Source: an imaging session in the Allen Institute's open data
# Inhibitory neurons that do more when the stripes repeat

Show visual cortex the same pattern twice and its neurons usually answer less the second time. Most inhibitory neurons in this mouse did the opposite. Of 455 cells in the upper layers of primary visual cortex, 269 were more active when a bold grating had the same orientation as the one before. Only 24 were less active.

The likely reason is that strong gratings mostly turn these cells down. The population was more active for a faint grating than for a bold one, and fast, bold gratings pushed it well below its level on a blank screen. This suppression behaved like a visual response in its own right. It arrived late, depended on orientation and seemed to weaken on repetition. Much of what looks like tuning and memory in these cells may belong to whatever suppresses them.

## The circuit and the experiment

Cortical inhibition comes from several families of interneuron. Parvalbumin (PV) cells inhibit the cell bodies of excitatory neurons, and somatostatin (SST) cells inhibit their dendrites. VIP cells mainly inhibit SST cells, which inhibit them in return. Lamp5 and Sncg cells are further families, common near the surface. Earlier work found that VIP cells favour low contrast and SST cells high contrast (Millman et al., 2020, PMC7591255). Gratings excite PV and SST cells and suppress Sncg cells (Bugeon et al., 2022, PMC9279161).

Here a four-month-old male mouse carried the calcium indicator jGCaMP8s under a genetic driver common to all inhibitory neurons. The families were therefore seen together but could not be told apart, and every family name attached to a result below is a guess. Eight planes, each 400 µm wide, were imaged from 44 to 314 µm deep, roughly from layer 1 to the bottom of layer 2/3. Cells that might appear in two planes were counted once.

The mouse had no task. For an hour it watched 1,095 gratings drifting in eight directions, each for 2 seconds followed by 1 second of grey, with 25 blank trials mixed in. Contrast blocks varied contrast from 5% to 80% at a drift rate of 1 Hz. Speed blocks varied the rate from 1 to 15 Hz at 80% contrast. Each kind of block ran twice, with six minutes of grey in the middle, which sets the grey-screen level used below. The mouse ran for 80% of the session, typically at 41 cm/s, so this is a picture of a very active animal.

Activity is given in points, one point being 1% of a cell's average fluorescence. Values after ± are standard errors across trials.

## Most interneurons prefer faint, slow gratings

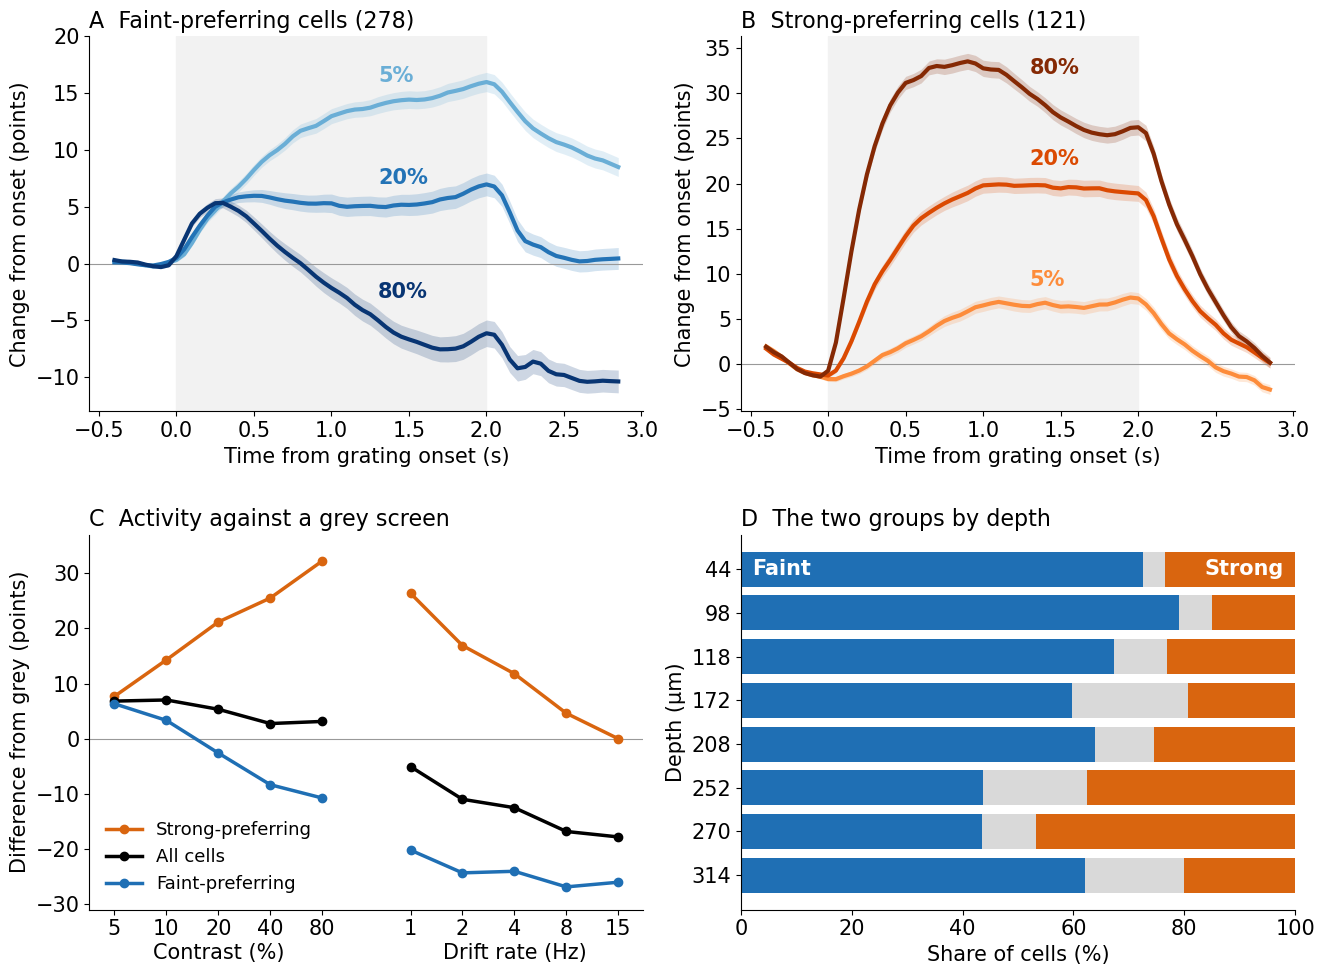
As contrast rose, activity fell in 278 cells (61%) and rose in 121 (27%). I call these faint-preferring and strong-preferring, though they are two sides of a continuum. Of the cells with a clear trend in one contrast block, 93% kept its sign in the other. The two sides nearly cancelled. The whole population stood 6.8 points above its grey-screen level at 5% contrast and only 3.1 points above it at 80% (panel C).

Timing suggests how the preference for faint gratings arises. Faint-preferring cells began to rise at every contrast, and about 0.3 seconds after onset the responses were indistinguishable (panel A). At 5% they kept climbing, to 16 points. At 80% they turned round and ended 7 points below where they began. Strong-preferring cells had already passed half their peak at 0.2 seconds (panel B). This fits an excitation that saturates at very low contrast, followed by a suppression that keeps growing with contrast.

Faint-preferring cells made up 74% of the top three planes and 44% at 252–270 µm, but 62% again in the deepest plane (panel D). They are too numerous to be VIP cells alone, and they were not uniform. A 5% grating lifted 131 of them above their grey-screen level. Another 82 stayed below it, but these had been pushed down by earlier gratings and recovered during the faint one much as on a blank trial.

Speed lowered activity further. It fell with drift rate in 70% of cells, and at 15 Hz, 72% were below their grey-screen level. The shortfall averaged 18 points and reached 39 in the layer 1 plane. It was just as large when only running trials were counted. Much of it was left over from earlier gratings, and against blank trials in the same blocks it was 8.3 ± 1.4 points. Since even the strong-preferring cells lost their response at 15 Hz, part of the fall with speed is probably a loss of excitation. A minority of 65 cells (14%) preferred faster drift and ramped up through the whole 2 seconds. Of these, 49 were also faint-preferring, as if weak and very fast gratings both freed them from the same restraint.

## A repeated orientation suppresses less

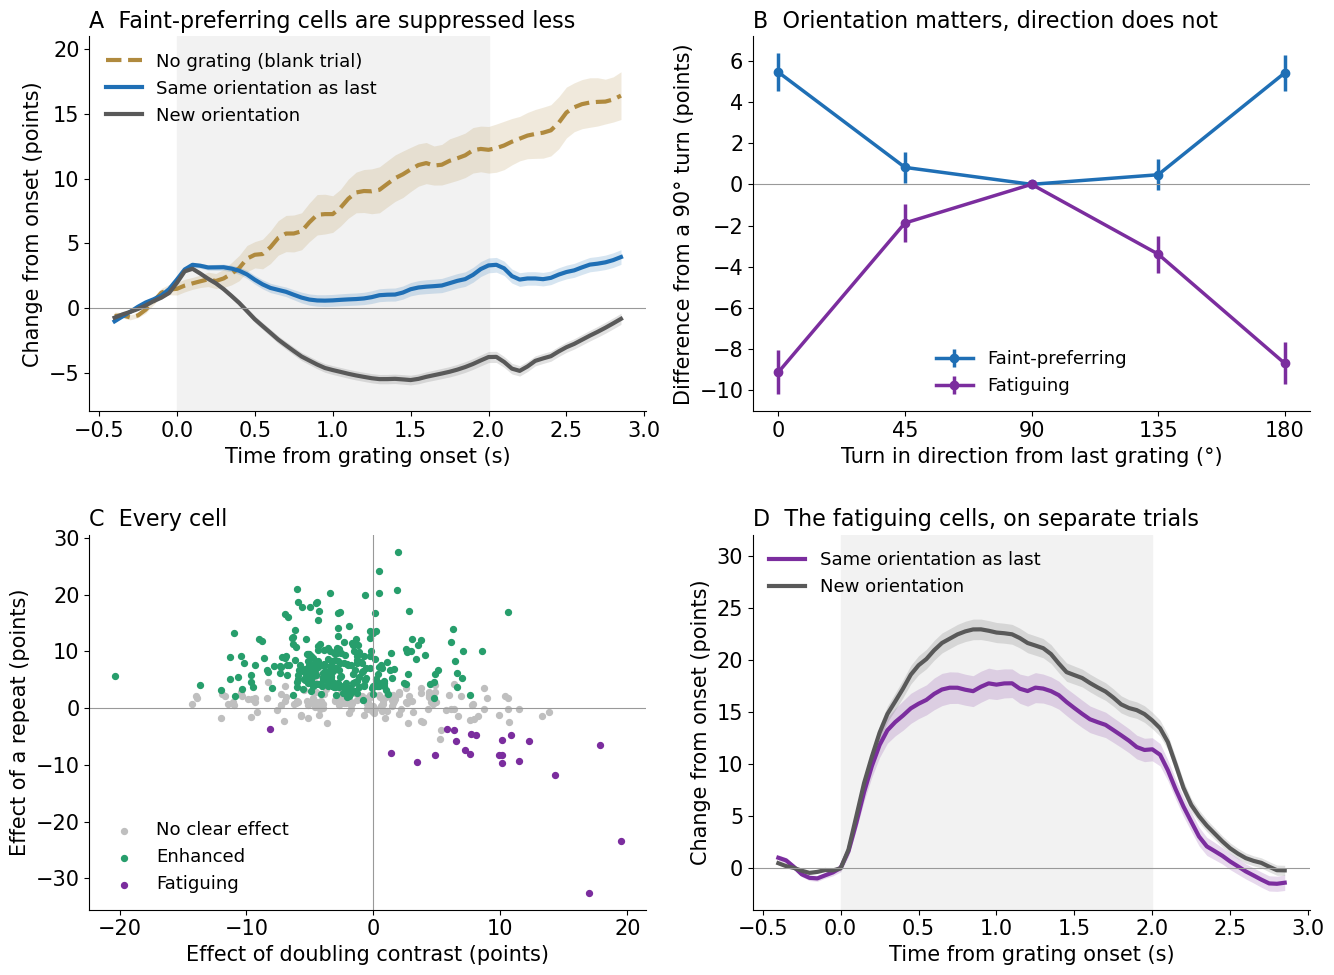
In the speed blocks, 150 of 532 successive gratings happened to repeat the previous orientation. A new orientation pushed the faint-preferring cells 4.6 points below their level at onset. A repeated one left them 1.1 points above it (panel A). On blank trials they recovered by 9 points, so a repeat removed only about 40% of the suppression. With stimulus and running matched, a repeat was worth 5.6 ± 0.7 points over a right-angle turn, about as much as halving the contrast. Individually, 198 of the 278 faint-preferring cells were enhanced and one was reduced.

The memory was for the angle of the stripes. A grating that reversed direction gave the same gain as one that kept it, while a turn of 45° gave less than 1 point (panel B). The effect survived a change of drift rate. It was also brief, shrinking to 2.3 ± 0.9 points when one different grating came between the pair and to little or nothing when two did.

Leftover calcium does not explain it. The cells entered both kinds of trial at the same level and gave the same first rise, and the traces parted only after about 0.2 seconds. The mouse did not measurably change pace for repeats. Eye movements that follow the stripes should differ between a repeat and a reversal, yet the effect did not. The orientation of the next grating, which the cells could not know, had no effect, and none of 500 mismatched stimulus sequences came near the real value. The surrounding mesh of inhibitory fibres showed the effect too, but the cell bodies kept 4.9 points with that signal fully subtracted.

The enhancement appeared in both speed blocks (5.5 and 6.1 points) and in both contrast blocks (2.6 and 5.3, each ± 1.1).

The simplest mechanism is that the suppression is fed by orientation-selective neurons, or synapses, that tire. A repeated orientation calls on the tired set, and a new one recruits a fresh set. One result fits this poorly. A 5% grating, which should hardly tire that pathway, boosted a following repeat nearly as much as an 80% one did (3.2 and 4.2 points, each ± 1.2). Extra excitation on repeats would also explain the enhancement, and calcium imaging cannot exclude it. VIP and PV cells are known to grow more active during a single prolonged grating, while most SST cells fade (Heintz et al., 2022, PMC8873261). The enhancement here is specific to orientation and bridges a blank gap.

## A small, mostly deep group does the opposite

If the suppression tires, some cells should be seen tiring. The strong-preferring group as a whole did not, and gained 1.3 points on repeats. But 24 cells fatigued (panel C), and 22 of them were strong-preferring. Seventeen lay at 252 µm or deeper, in planes that held 39% of all cells and half of the strong-preferring ones. Their dependence on the turn between gratings mirrored that of the faint-preferring cells (panel B).

These cells were identified in the speed blocks, so the contrast blocks give an independent check. There a repeat cut their response from 20 to 16 points (panel D), and all but one changed in the same direction. They also stood apart by continuing to respond to fast drift. At 15 Hz they were 16 points above grey, while the other strong-preferring cells were 5 below.

Their trial-to-trial fluctuations were distinctive too. With grating and running matched, the other strong-preferring cells rose and fell together with the faint-preferring cells (correlation +0.69), whereas the fatiguing cells went against them (−0.43). The negative sign depends on removing the glow of surrounding fibres. Without that correction the values were +0.80 and +0.10, and only nine cells fatigued clearly. The difference between the groups is therefore firmer than the opposition or the exact count.

My guess is that these are SST cells, which respond well to large, high-contrast gratings and inhibit other interneurons. They cannot be the whole explanation. Their activity fell by more than half between 1 and 15 Hz, while the faint-preferring cells sank further. They also mirrored the orientation bias described next only in part, favouring oblique gratings by 5 to 8 points at 10–40% contrast but not reliably at 80%.

## Oblique gratings suppress more than cardinal ones

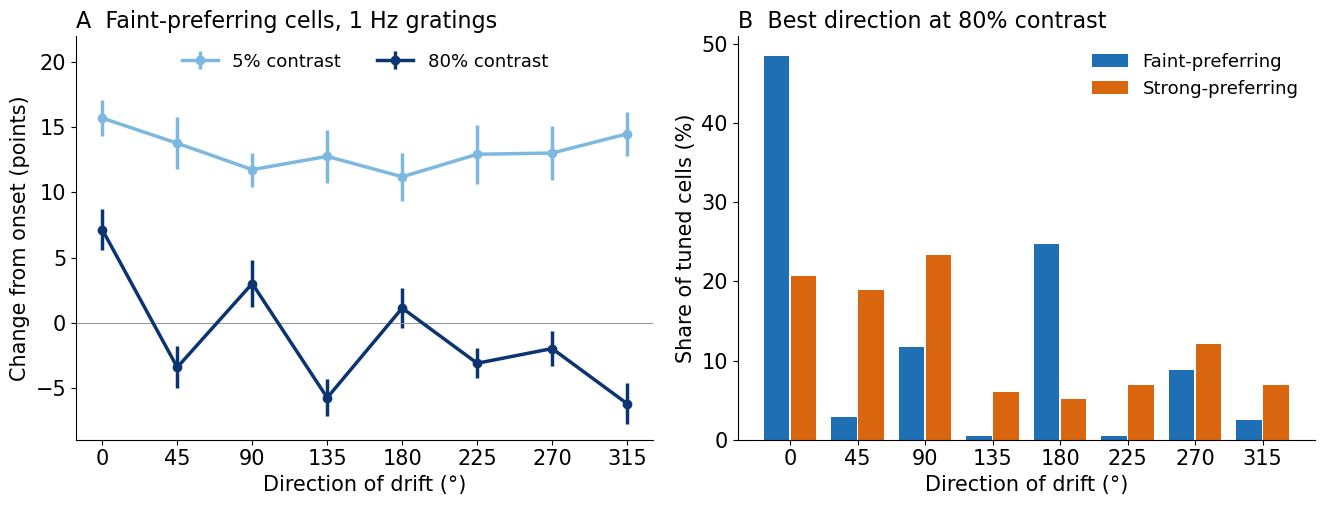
At 80% contrast and 1 Hz, oblique gratings lowered the faint-preferring cells by 4.6 points from onset. Vertical and horizontal gratings, the cardinal orientations, raised them by 2.2, still about 11 points short of their response at 5% (panel A). The cells agreed to a remarkable degree. Of 239 direction-tuned faint-preferring cells, 94% did best with a cardinal direction, against 50% expected by chance and 61% among strong-preferring cells (panel B). Nearly half favoured 0°, which is front-to-back motion in the Allen Institute's usual convention, though all absolute angles here are inferred from the numbering of the stimuli. The bias held in all four blocks, and the mouse ran slightly slower, not faster, during cardinal gratings.

The bias grew with contrast. The cardinal advantage was 1.3 ± 1.0 points at 5% contrast and 8.5 ± 1.4 at 80%. It then faded with speed and reversed at 15 Hz (−4.0 ± 1.2). This differs from the report that VIP cells answer almost only to front-to-back motion at low contrast (Millman et al., 2020). Here all eight directions drove the broader faint-preferring group at 5% contrast, with no reliable lead for 0°.

A shared bias did not make the cells interchangeable. The full population identified the direction of a single held-out grating 67% of the time at 5% contrast and 91% at 80%, where chance is 12.5%.

Cardinal edges are common in natural scenes, and mouse visual cortex is known to over-represent them (see PMC9588922). Extra excitation at those angles could offset part of the suppression. A more speculative idea is that constant exposure to cardinal edges keeps their suppressive pathway partly tired, so that they always act like repeats. Eye movements that track some directions better than others could also contribute.

## A strong grating leaves the population low for seconds

A second kind of memory depended on the strength of the previous grating. After an 80% grating, compared with a 5% one, faint-preferring cells were 11.4 ± 0.8 points lower during the next. The deficit was 3.6 points one grating later and gone by the third. Strong-preferring cells were also lower, by 4.5 ± 0.6 points.

The two effects may differ in origin. Strong-preferring cells started the next trial slightly higher and still responded less. That could be adaptation, or a lingering suppression hidden at onset by their own leftover calcium. In faint-preferring cells, the level just before onset accounted for nearly all of the deficit. They had simply not recovered, and slow calcium handling could contribute as much as slow firing.

Context therefore set the level of inhibitory activity. The 80%, 1 Hz grating occurred in both kinds of block, and the population was about 8 points lower for it in the speed blocks, where every grating was strong. The gap was 14 points in layer 1 and 4 to 7 points below 200 µm. It appeared in both halves of the session, and the mouse ran faster on those trials, so neither fading fluorescence nor less running explains it.

## Activity falls when the mouse keeps still

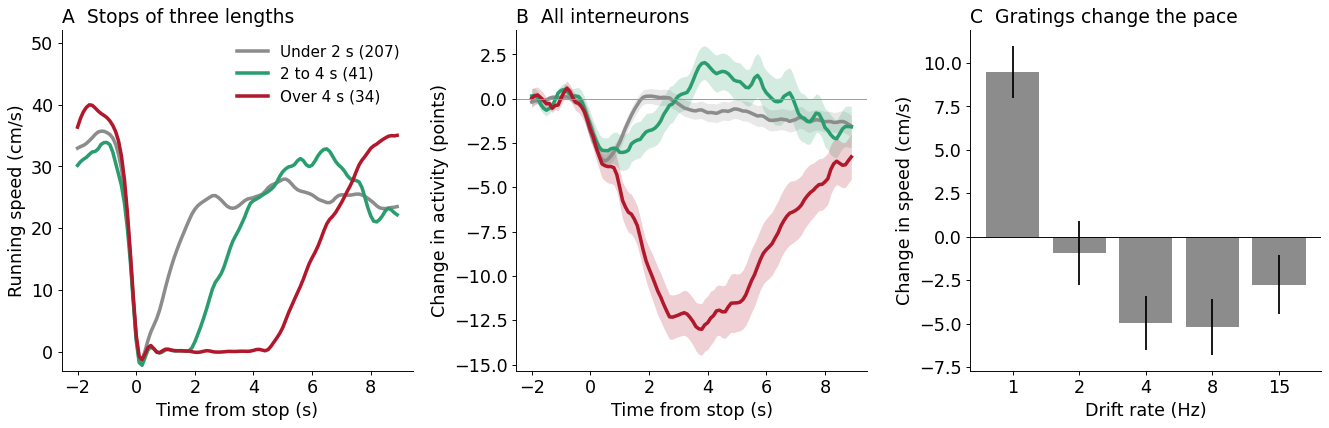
While the mouse kept moving, its speed hardly mattered to the population, whose activity differed by just 1.3 points between slow walking and running above 45 cm/s. Brief stops mattered little more, with a dip of 3.4 points across 207 pauses shorter than 2 seconds. In the 34 stops longer than 4 seconds, however, activity fell by 12.6 ± 1.3 points (panels A and B). Three quarters of the cells fell reliably and only eight rose. Faint-preferring and strong-preferring cells, which disagree about contrast, fell about equally. Every long stop on the grey screen showed the fall.

At 1.5 to 2 seconds, activity was already down 8.3 points in stops that would last, but only 2.1 points in stops that would end within 4 seconds. Fidgeting accounts for at least half of this gap. Although its average speed was near zero, the wheel kept rocking in three quarters of the 2 to 4 second stops and in only a quarter of the long ones. Activity fell by 9.7 ± 1.0 points when the wheel was truly still and by 0.2 ± 1.1 when it rocked.

Even small movements, or the arousal that goes with them, therefore seem enough to keep these cells active. Cholinergic fibres in cortex stay active during locomotion and track the pupil (Reimer et al., 2016, PMC5105162), and such an input could bridge a short pause. No pupil or eye record was available to test this. A shift of focus is an unlikely cause, because cells seen in two neighbouring planes dimmed in both.

The gratings also steered the mouse. In the speed blocks it accelerated by 9.5 cm/s for 1 Hz gratings and slowed by about 5 cm/s at 4 and 8 Hz (panel C). Given how little speed mattered to the cells, these changes are too small to account for their visual tuning.

## Activity is dense, except in a few cells near the surface

The typical interneuron moved up and down around a sustained level. On a scale from 0, equally active for all gratings, to 1, active for only one, the median cell scored 0.13 by fluorescence and 0.4 by inferred firing. That sustained activity is what gives suppression room to carry a signal.

Seventeen cells lay at the other extreme, staying fairly quiet between large events. A typical event nearly doubled the cell's fluorescence and lasted 1.6 seconds at half height. Events came about 1.4 times a minute during grating blocks and 0.3 times a minute on grey. All 17 lay in the top 118 µm, where they made up 10% of cells. None appeared among the 285 deeper cells, although many of those were recorded just as cleanly. Most were selective for particular gratings, about half favouring faint ones and half strong, so they look more like the selective end of the superficial population than a single bursting type.

## What this suggests

In this one running mouse, the upper layers did not recruit more interneuron activity overall as the stimulus grew stronger. They shifted it from a large majority, most dominant near the surface, to a smaller and deeper minority. A repeated orientation partly restored the majority, much as a weaker stimulus would, but lowered only a few of the minority. If the majority mainly inhibits excitatory cells, this would add to the fading of responses to repeated patterns. If it mainly inhibits other interneurons, it would oppose that fading. Excitatory cells were not recorded, so both readings remain open. The testable prediction is that the 24 fatiguing cells are SST cells, and that silencing such cells would reduce both the suppression by strong gratings and the advantage of a repeat.

